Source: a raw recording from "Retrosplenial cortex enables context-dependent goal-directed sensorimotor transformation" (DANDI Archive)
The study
Thirsty head-fixed mice learn to lick for water within 1 s of a 3 ms single-whisker deflection, but only during one of two background noises, which alternate every 20 trials; licking after a 10 ms tone is always rewarded. The authors ask how context changes the flow of cortical activity from sensation to movement.

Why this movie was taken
It is one of many sessions, here a calcium-insensitive control. Awake mouse PB195 (female, P86) carries tdTomato (line inferred; the file says jRGECO1a), so brightness changes reflect blood, movement or stray light, not calcium. Left dorsal cortex is imaged through the cleared skull; single cells are not resolved. Anterior is right, lateral up, midline along the bottom; the top right corner is outside the brain. Greyscale shows dF/F minus each pixel's 25th percentile, from -0.9% (black) to +5.1% (white), without haemodynamic, motion or bleaching correction here. Fifteen raw frames (100 Hz) are averaged per frame, 0.15 s apart, for about 30 s, with slight smoothing. Pixels are given as 27.8 µm; the picture is enlarged 2x. Brown noise plays (whisker not rewarded). Whisker deflections at 2.9 and 12.5 s and a no-stimulus trial at 23.7 s had no lick response; other movements are not listed.

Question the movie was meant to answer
Without a calcium sensor, does the signal change during the task, and if so where and when relative to the events?

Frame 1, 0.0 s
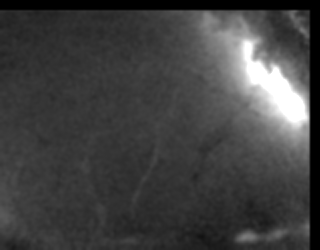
This is the left dorsal cortex of an awake mouse, seen through cleared skull as a sheet of neurons and glia threaded by pial vessels that drain partly toward the midline sinus. A whisker deflection normally excites the whisker sensory areas, in the posterolateral part of this view, and activity can then spread to frontal motor areas that drive licking. Active cortex also draws in blood over about a second, and arousal or movement changes vessel calibre more broadly. tdTomato does not sense calcium, so spiking cannot brighten it directly; haemoglobin absorption, tissue displacement and stray light can. The recording therefore asks how much apparent "activity" these alone produce around two unrewarded whisker stimuli.

No stimulus has yet arrived, and most of the cortex sits about 0.4% above its own low baseline, with no focus over the whisker areas. Thin vessels running toward the midline stand out slightly from the tissue, probably through small differences in blood content or position. The exception is the anterolateral brain edge, which exceeds the +5.1% limit, with a weaker patch near the anterior midline. With no trial event to evoke it, this probably reflects movement shifting a steep tissue border, or blood or stray light there; one frame cannot separate these.

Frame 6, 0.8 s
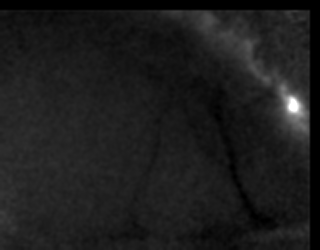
The pial vessels are probably filling with more blood. Without any stimulus, the central vessel flips from slightly brighter than the surrounding cortex to darker by 0.5 s, then softens. A longer frontal vessel, also running toward the midline, emerges dark from 0.3 s and stays dark. Extra haemoglobin would absorb more excitation light and tdTomato emission. Each vessel appears as a single dark line rather than paired bright and dark borders, which favours blood over a simple sideways shift, though slight focus change or displacement could contribute.

The cortical sheet also dims by about half a percent. The anterolateral edge fades fastest at first, shrinking to one focus, and the anterior midline patch weakens. This fits relaxation after an earlier movement or vascular change, with stray light still possible. The whisker areas show no separate focus, so spontaneous non-calcium signals already reach sizes that could be mistaken for activity.

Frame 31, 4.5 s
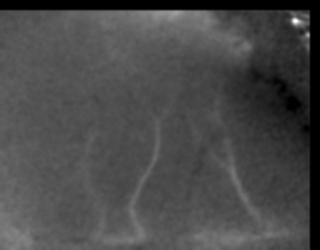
The pial vessels are probably losing blood: the central and frontal vessels fade from dark at 1.4 s to nearly invisible by 2.0 s, then stand out bright by 3.9–4.5 s, joined by the midline and, after a dark spell near 3.0–3.6 s, by a posterior vessel. Less haemoglobin absorbs less light, which could also explain the roughly 1.3% brightening of the cortical sheet from 3.3 to 4.2 s. On top of this drift, the posteromedial corner and midline dip briefly about every 0.6 s, taking the medial cortex with them. Breathing could pace this through venous pressure or brain movement; awake mice breathe nominally near 2.5 Hz (PMC6893036).

The sheet peaks at 2.6 s and is already falling when the whisker is deflected at 2.9 s. At 3.0 s most medial and frontal cortex is below -0.9% while the lateral cortex is spared, and within 0.3 s this clears. The whisker areas show no distinct bright or dark focus. Local functional hyperaemia would usually darken this signal, so the later brightening more likely reflects vascular tone, venous volume or arousal; one trial cannot exclude a contribution from the stimulus.

The anterolateral edge flares at 1.2–1.4 s, darkens anteriorly by 2.7 s, partly recovers, then is darkest at 3.5 s. Swings this fast, beginning before the stimulus, favour movement or stray light, as do bright spots outside the brain. They weaken my earlier idea of simple relaxation.

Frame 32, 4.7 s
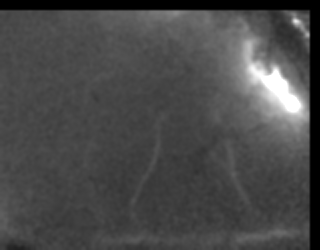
The mouse has probably just moved, shifting the brain slightly beneath the skull. Within 0.15 s part of the anterolateral border swings from below -0.9% to above +5.1%, with a halo reaching into the frontal cortex. tdTomato cannot report spiking, and a blood change of this size would be unusually fast, so displacement of a steep tissue border or stray light fits better. The posteromedial corner dims in the same step, but it has been dipping repeatedly while the border did other things, so the coincidence is weak evidence for a tilt.

The central and frontal vessels lose much of their bright contrast in the same step, the posterior vessel nearly vanishes, and the cortical sheet dims slightly. This weakens my account of the vessels as slow blood loss alone: displacement, focus change or a breath-paced dip probably contributes, although a body movement could also push blood quickly through the veins.

The whisker areas still show no focus 1.8 s after the deflection, so the frontal halo is unlikely to be a sensory response and could be mistaken for motor activity.

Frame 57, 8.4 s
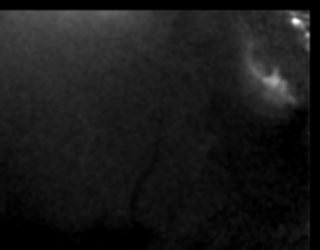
The cortex has probably refilled with blood while the mouse made another movement. The central and frontal vessels all but vanish by 5.1 s, brighten briefly at 5.4–5.9 s, then lose contrast by 6.6–6.9 s. The frontal vessel turns dark at 7.5 s, a lateral vessel is dark at 7.8 s and the central one at 8.4 s, while the cortical sheet falls by nearly 1%, as expected if haemoglobin absorbs more light. In other awake mice, movement or arousal dilates cortical vessels over a second or two, which could link this dimming to the earlier movements.

The anterolateral border follows a different course: it peaks at 4.8 s, shrinks to a spot at 5.8 s, flares widely over frontal cortex at 6.6 s, then fades. Such fast reversals again favour displacement or stray light.

By 8.4 s the medial and frontal cortex is darkest, leaving the posterolateral cortex relatively bright. This broad gradient resembles the one at 3.0 s but comes 5.5 s after the deflection and without a discrete focus, so it is not a convincing whisker response; uneven blood volume or brain tilt fits better. The posteromedial corner's darkening in the same frame is one of its repeated brief dips and adds little to the case for tilt.

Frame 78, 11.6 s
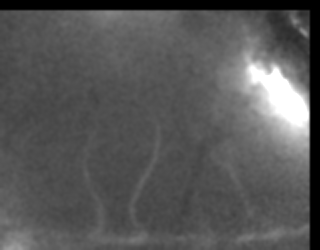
The cortex has probably lost blood again: the posterior and central vessels turn bright by 9.0 s and the frontal one by 9.5 s, while the cortical sheet climbs about 1.3% and its earlier gradient largely levels out. The vessels peak at 10.2 s and again, with the midline, at 11.1 s, as expected if less haemoglobin absorbs light along the venous route. The previous bright phase was near 4.2 s, so this could be slow vasomotion, reported at 0.05–0.25 Hz in awake mice and strongest in arterial walls (PMC12361817), although two cycles cannot establish a rhythm. No whisker stimulus has come since 2.9 s, so the swing needs no sensory drive.

Movement is probably superimposed. The anterolateral border flares at 8.6 s as the lateral cortex brightens, darkens at 9.3 and 10.4 s, and flares at 9.9 and 11.6 s within overlapping outlines. At 9.8 s all three vessels nearly lose contrast and recover within 0.3 s; at 11.6 s the frontal vessel loses more than the central one, so local displacement or focus affects it as well as blood. The posteromedial corner dips both during and between flares, so it does not trace one simple tilt.

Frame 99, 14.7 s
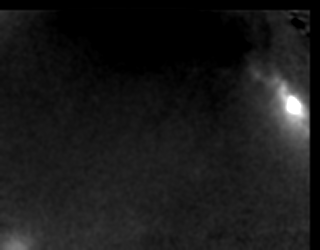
The cortex probably refills with blood before the whisker stimulus reaches it. The pial vessels and midline have already lost contrast by 12.0 s, and by 12.6 s, just after the 12.5 s deflection, they have merged into a cortical sheet about 1% dimmer. This second bright-to-dim swing keeps vasomotion plausible: the bright phases peaked about 6–7 s apart, near 0.15 Hz and within the vasomotion band.

After the deflection, the whisker areas show no bright focus. The posterior cortex is slightly darker than the anterior at 13.2 s, then the gradient weakens. A movement probably follows: the anterolateral border flares at 13.8–14.1 s and collapses to a spot by 14.7 s, while much of the lateral cortex falls below -0.9%. Hyperaemia evoked by the stimulus could darken cortex at 2.2 s, but this zone is broad, extends well anterior, appears within 0.6 s and contains no dark vessels. Tilt, displacement or a shadow fits better, though a vascular contribution remains possible.

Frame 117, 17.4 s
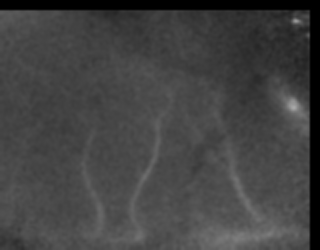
The cortex has probably lost blood for a third time: after the sheet is dimmest at 15.5 s, the central and frontal vessels emerge faintly at 15.6 s, and by 17.3 s both stand out bright with the posterior vessel and midline, the sheet having climbed about 1.8%. Bright phases near 4.2, 10.2–11.1 and 17.3 s now suggest slow vasomotion near 0.15 Hz. The first came under 2 s after a deflection and this one about 5 s after, so a fixed stimulus-evoked response is unlikely.

Probable movements interrupt the rise. The anterolateral border flares at 15.5 s, falls below -0.9% over a broad zone at 16.2 s and flares more weakly at 16.5 s. In that last frame the posterolateral cortex brightens, the posteromedial cortex drops below -0.9%, and the posterior and frontal vessels almost vanish, returning by 16.8 s. Blood would hardly empty and refill this quickly, so tilt or focus change fits better. The lateral dark zone lasts about 1.5 s and lifts by 16.4 s; a change of posture or a shadow could explain it, and blood cannot be excluded. The posterolateral brightening overlaps the whisker areas but comes 4 s after the deflection, so it could be mistaken for sensory activity.

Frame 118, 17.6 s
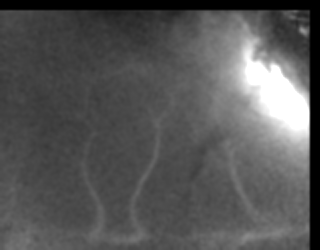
The mouse has probably moved again, shifting the anterolateral brain border while cortical blood volume stays nearly constant. Within 0.15 s a single spot there expands into a broad zone above +5.1%. Its sharp, notched outer side and smooth halo over frontal cortex fit a displaced tissue border plus scattered or stray light; neither spiking nor slow vasomotion explains so abrupt a jump.

The central and posterior vessels stay bright, so the low-blood phase seen at 17.4 s probably continues beneath the movement. The frontal vessel alone loses its lateral stretch and weakens, much as in the 11.6 s flare, which supports local displacement or focus change there. The posteromedial corner now brightens with the border, opposite to 4.7 s; since it dips on its own fast schedule, neither coincidence says much about tilt.

The whisker areas show no focus, and the last deflection was 5 s ago. The halo reaches frontal cortex without any calcium sensor or recent stimulus, so it could pass for movement-related neural activity.

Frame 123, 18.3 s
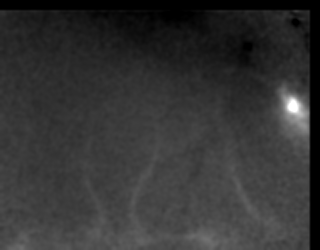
The mouse's brain is probably settling back after the movement while the cortex begins to refill with blood. The anterolateral border flare widens until 17.7 s, then retracts to one spot by 18.3 s. The frontal halo disappears, leaving the lateral cortex darker than the rest. This decline over about 0.6 s resembles a returning tissue border or stray light, and neither spiking nor slow vasomotion is needed.

The cortical sheet dims by about half a percent and all three vessels lose roughly a third to a half of their contrast, as expected if the third low-blood phase is ending. But all three are faintest at 18.1 s, as the midline dips, and partly return at 18.3 s, so the fast, possibly breath-paced dip or a focus change contributes.

A dark streak between the central and frontal vessels, probably another vessel, stands out most at 17.9 s and fades as the bright vessels do. It was already dark at 17.4 s, before the flare, so its contrast follows the cortical brightness rather than the border. The whisker areas show no focus.

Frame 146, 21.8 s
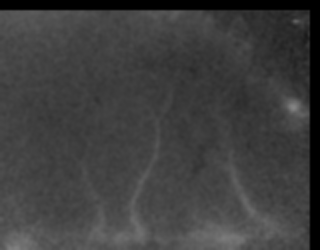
The cortex has probably filled sharply with blood and then emptied again, with movement superimposed. After the anterolateral border flares at 18.9 s, the central and frontal vessels and parts of the midline turn dark by 19.5 s. By 20.1 s most medial and frontal cortex is below -0.9%, while the posterolateral cortex is relatively spared, much as at 3.0 s but with no recent stimulus. By 20.6 s all three vessels are bright again, peaking at 21.0 s as the medial cortex reaches about +1%, then fading slightly.

The medial cortex rebounds by almost 2% in 0.6 s, fast for vasomotion, so a movement-driven venous surge, tilt or focus change probably contributes. This bright phase comes less than 4 s after the last, which weakens my 0.15 Hz rhythm.

The border's notched outline is bright at 18.9 s but dark in the same place at 20.6 s, after lying below -0.9% over most of its width near 20.0 s. A fixed structure gaining and losing light, through stray light or axial motion, now fits better than a border sliding sideways. The last deflection was over 6 s before the flare, and the whisker areas show no discrete focus.

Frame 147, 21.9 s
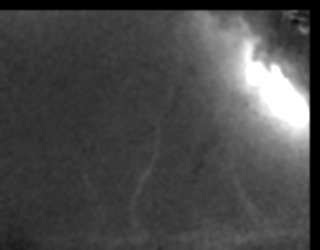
The mouse has probably moved again, this time with no whisker stimulus for over 9 s. Within 0.15 s the anterolateral border grows from one faint spot to a broad zone above +5.1%, with a halo over lateral frontal cortex. Its notched outer side again resembles earlier flares, which supports a fixed structure catching more light, through axial motion or stray light. The changing spots outside the brain fit this too. Neither explanation needs spiking.

The pial vessels lose much of their bright contrast in the same step: the frontal vessel fades most, the posterior one nearly vanishes, and the central one survives faintly. The midline patches dim and the posteromedial corner turns from bright to dark. Because these regions dip together about every half second with or without a flare, a breath-paced change probably coincides with the movement here. Such an abrupt loss favours displacement or focus change, although a quick venous surge could contribute. The posterior cortex dims only slightly, and the whisker areas show no focus.

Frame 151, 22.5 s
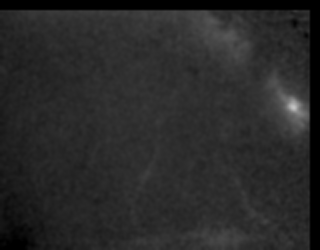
The mouse's brain probably settles back after the movement while fast, possibly breath-paced dips continue in the medial cortex. The anterolateral flare collapses from a broad zone above +5.1% to one small spot by 22.2 s. That spot then fades in place and the frontal halo goes with it, which supports a fixed structure losing light rather than a border sliding away. As the flare retreats, the central and frontal vessels regain bright contrast by 22.2–22.4 s and the posteromedial corner brightens. Part of their loss at 21.9 s was therefore brief, over a low-blood phase that had not yet ended.

By 22.5 s both vessels have faded, the cortical sheet has dimmed by about 0.3% and the corner has dropped below -0.9%, with no new flare. Blood refilling could explain the vessels and sheet, but so abrupt a drop shared by corner, midline and vessels is the next of the dips that recur about every 0.6 s. Breathing fits this better than a separate body movement, and the border evidently does not share its cause. The whisker areas show no focus.

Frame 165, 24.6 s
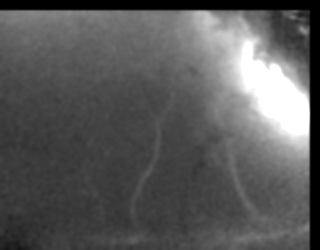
The cortex probably fills with blood and then loses it quickly, before another movement. The cortical sheet is dimmest near 23.4–23.6 s, when the posterior vessel is dark and the central one nearly vanishes. By 24.3 s all three vessels are bright and the sheet has risen roughly 1.5%. Less haemoglobin could explain both, but a rise in 0.7 s, only about 3 s after the last peak, is fast for vasomotion and further weakens that rhythm; axial motion or a movement-driven venous surge probably contributes.

This rise begins as the 23.7 s no-stimulus trial does. It includes the whisker areas without a discrete focus, so trial timing alone could make it look like a response. The dark streak between the central and frontal vessels is clearest at 24.3 s, before the flare, again following cortical brightness.

By 24.6 s the anterolateral border, dark at 23.3 s, flares in its notched shape and casts a halo over frontal and lateral cortex. The vessels weaken and the posteromedial corner darkens, as at 21.9 s, another flare that coincides with one of the corner's fast dips.

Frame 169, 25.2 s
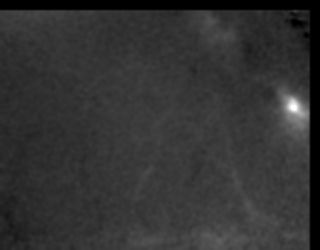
The mouse's brain probably rebounds from the movement while the medial cortex keeps its fast rhythm. The anterolateral flare widens until 24.8 s, then shrinks through the same notched outline to one spot by 25.2 s, and the frontal halo goes with it. This again suggests a fixed structure losing light.

The posteromedial corner flips from dark to bright by 24.8 s, while the flare is still growing, and the midline brightens too. The central and frontal vessels stay bright until 25.1 s. Within the next 0.15 s the posterior vessel disappears, the central one loses about half its contrast and the frontal one a third, the corner's brightness is lost and the cortical sheet falls by about 0.3%. Blood refilling could contribute to the longer dimming since 24.3 s, but a step this fast and shared, coming 0.6 s after the last corner dip, fits the same possibly breath-paced change that followed the 21.9 s flare. The whisker areas dim with their surroundings and show no focus.

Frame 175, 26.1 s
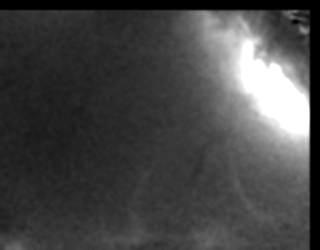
The mouse's brain probably keeps making small, quick movements, then a larger one begins. By 25.4 s the central and frontal vessels and the posteromedial corner have regained brightness; they fade together at 25.8 s and partly return at 25.9 s. Blood volume could hardly refill and empty that fast by vasomotion. Three such dips at 24.6, 25.2 and 25.8 s, spaced 0.6 s apart, make breathing the likeliest pacemaker, through brain movement or venous pressure, though no trace here tests it.

The anterolateral border follows its own course: its dark anterior strip clears by 25.8 s, then light fills the notched outline and exceeds +5.1% by 26.1 s, again with a frontal halo.

Meanwhile the posterior cortex, including the whisker areas, dims by roughly half a percent from 25.4 s without a focus. Blood refilling could contribute, since this decline outlasts the vessel flicker. With no recent stimulus, the frontal-bright, posterior-dim pattern could mimic motor activity.

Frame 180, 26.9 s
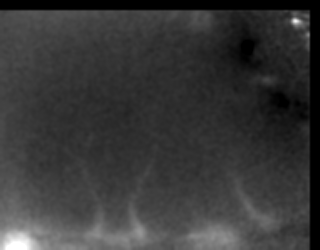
The mouse's brain probably settles back from the movement in two steps, possibly while blood leaves the medial veins. At 26.3 s the anterolateral flare shrinks, the posteromedial corner darkens and the cortical sheet dims together; the flare and corner partly recover by 26.4 s. So brief and shared a dip suggests axial motion or focus change, though the corner also dips without the border.

From 26.6 s the two ends of the cortex part: the flare collapses within its notched outline and leaves patches below -0.9% by 26.9 s, while part of the corner climbs above +5.1%, its highest level so far. This opposition could mean some tilt, or redistributed stray light, as one component of the movement.

The central, frontal and posterior vessels, nearly invisible until 26.6 s, brighten with the midline by 26.9 s, most strongly near their medial ends. Less haemoglobin there could explain this, but 0.3 s favours a movement contribution. Posterior cortex regains roughly half a percent, reversing the earlier frontal-bright gradient, so blood refilling was not sustained. The whisker areas show no focus, over 14 s after the last deflection.

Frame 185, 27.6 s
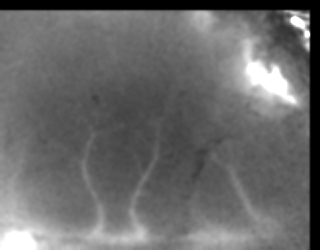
The cortex probably loses blood while a movement carries the anterolateral border from dark to bright. The central, frontal and posterior vessels, previously bright mainly near their medial ends, become bright along most of their length by 27.6 s, and the cortical sheet rises by about 1%. Less haemoglobin could explain both. However, the sheet has already reached that level at 27.3 s, and sheet and vessels dip together at 27.4 s before recovering, so a fast, possibly breath-paced dip or focus change is superimposed. Bright phases near 21.0, 24.3 and 27.6 s are about 3.3 s apart, quicker than typical vasomotion and perhaps paced by repeated movement.

The border falls below -0.9% over a broad zone by 27.2 s, then light returns as a spot at 27.4 s and fills the notched outline. The posteromedial corner fades as that spot forms, in the same dip as the vessels, then brightens together with the flare, so the tilt suggested at 26.9 s is insufficient.

The whisker areas brighten within a broad lateral rise, without a focus or recent stimulus.

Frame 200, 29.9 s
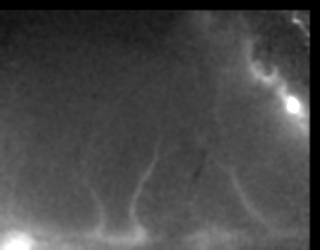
The cortex probably refills partly with blood over about 2 s, beneath another fast movement. The vessels are brightest at 27.8–27.9 s. The cortical sheet then falls by roughly 1%, and further in the posterolateral cortex, as expected if haemoglobin absorbs more light. The posterior vessel fades from its lateral end and has not recovered by 29.9 s, which suits slow filling, although the lateral weighting leaves room for tilt or shading. The central vessel keeps over half its contrast, and the midline and posteromedial corner stay well above their earlier levels, so the medial side has not returned to its start.

The anterolateral border again behaves differently. A zone below -0.9% opens at 27.9 s, closes, reopens at 28.4 s, then gives way to a flare at 29.1 s that shrinks to one spot in the same notched outline. The frontal vessel weakens with the flare and partly returns afterwards, again indicating local displacement or focus change.

The whisker areas dim without a focus. Across the movie, neither deflection evoked a discrete response there, yet blood and movement repeatedly produced percent-level signals that timing alone could mistake for activity; two stimuli cannot exclude a small evoked component.

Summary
TdTomato in the cortex does not sense calcium, so spiking cannot brighten it directly; blood, tissue displacement and stray light can. The pial vessels turned dark by 0.5-0.8 s, near 7.5-8.4 s and at 19.5-20.1 s. They stood out bright near 4.2, 10.2-11.1, 17.3, 21.0, 24.3 and 27.8 s, usually as the cortical sheet rose 1-2%, as expected if haemoglobin absorbed less light. Intervals shortened from 6-7 s to 3-4 s, so an early case for vasomotion weakened, and movement or venous surges probably contributed.

A faster rhythm rode on this: the posteromedial corner, midline, medial cortex and vessels dipped together about every 0.6 s. The anterolateral border did not follow it. It repeatedly flared above +5.1%, often within 0.15 s (4.7, 17.6, 21.9 s), through much the same notched outline without measurable sideways shift, and cast a halo over frontal cortex. This fits a fixed structure gaining light as the mouse moved. Neither deflection (2.9, 12.5 s) was followed by a whisker-area focus.

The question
Yes, the signal changes without a calcium sensor: about 1-2% across the cortical sheet, more at the anterolateral border, and along vessels and midline. At flares the tongue/jaw motor area jumped by about 0.8-1.6%, which could pass for licking activity. These changes began before any stimulus (0.0-0.8 s) and continued more than 14 s after the last one (26.9-29.9 s), so they were not consistently tied to task events. After the deflections, the whisker areas changed by less than 0.1% relative to their surroundings. Broad changes did follow (medial and frontal darkening at 3.0 s, brightening after 3.3 s, lateral darkening at 14.7 s), but the cortex was already dimming before both deflections, and a dark medial-frontal pattern like that at 3.0 s came at 20.1 s with no recent stimulus. A rise also followed the no-stimulus trial (24.3 s). Two stimuli without averaging or movement records cannot exclude a small evoked component.

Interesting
1. A dark streak between the central and frontal vessels appears whenever the cortex and veins brighten (11.6, 24.3, 29.9 s) and turns faintly bright when they darken. It rises only about 0.8 times as much as its surroundings, so it need not be dilating; it could be an artery whose blood content changes less. Confidence is low. Two-wavelength reflectance imaging and vessel angiography would test it.

2. Two rhythms may overlap. The dips near 1.8 Hz, also present in another recording of this mouse, are probably breathing, acting through venous pressure or brain movement. Awake mice breathe nominally near 2.5 Hz (PMC6893036). The 3-7 s swings could be vasomotion, but it is reported as strongest in arterial walls and weakest in veins (PMC12361817), and much spontaneous vascular signal follows body motion (PMC8802326). I am fairly confident that blood contributes to the slow swings, but unsure what drives them. Haemoglobin-sensitive reflectance recorded with pupil, respiration and body movement could separate these.

3. Border flares recur in one outline, with a halo over frontal cortex. They could mark a repeated behaviour, such as whisking or jaw movement, that shifts the brain or lets in light. In another calcium-insensitive mouse, the same border turned dark for over a second around each rewarded lick, so orofacial movement can move this signal strongly. I am fairly sure the flares are non-neuronal, but not which movement causes them. Synchronised face video and frames without excitation light would test this.

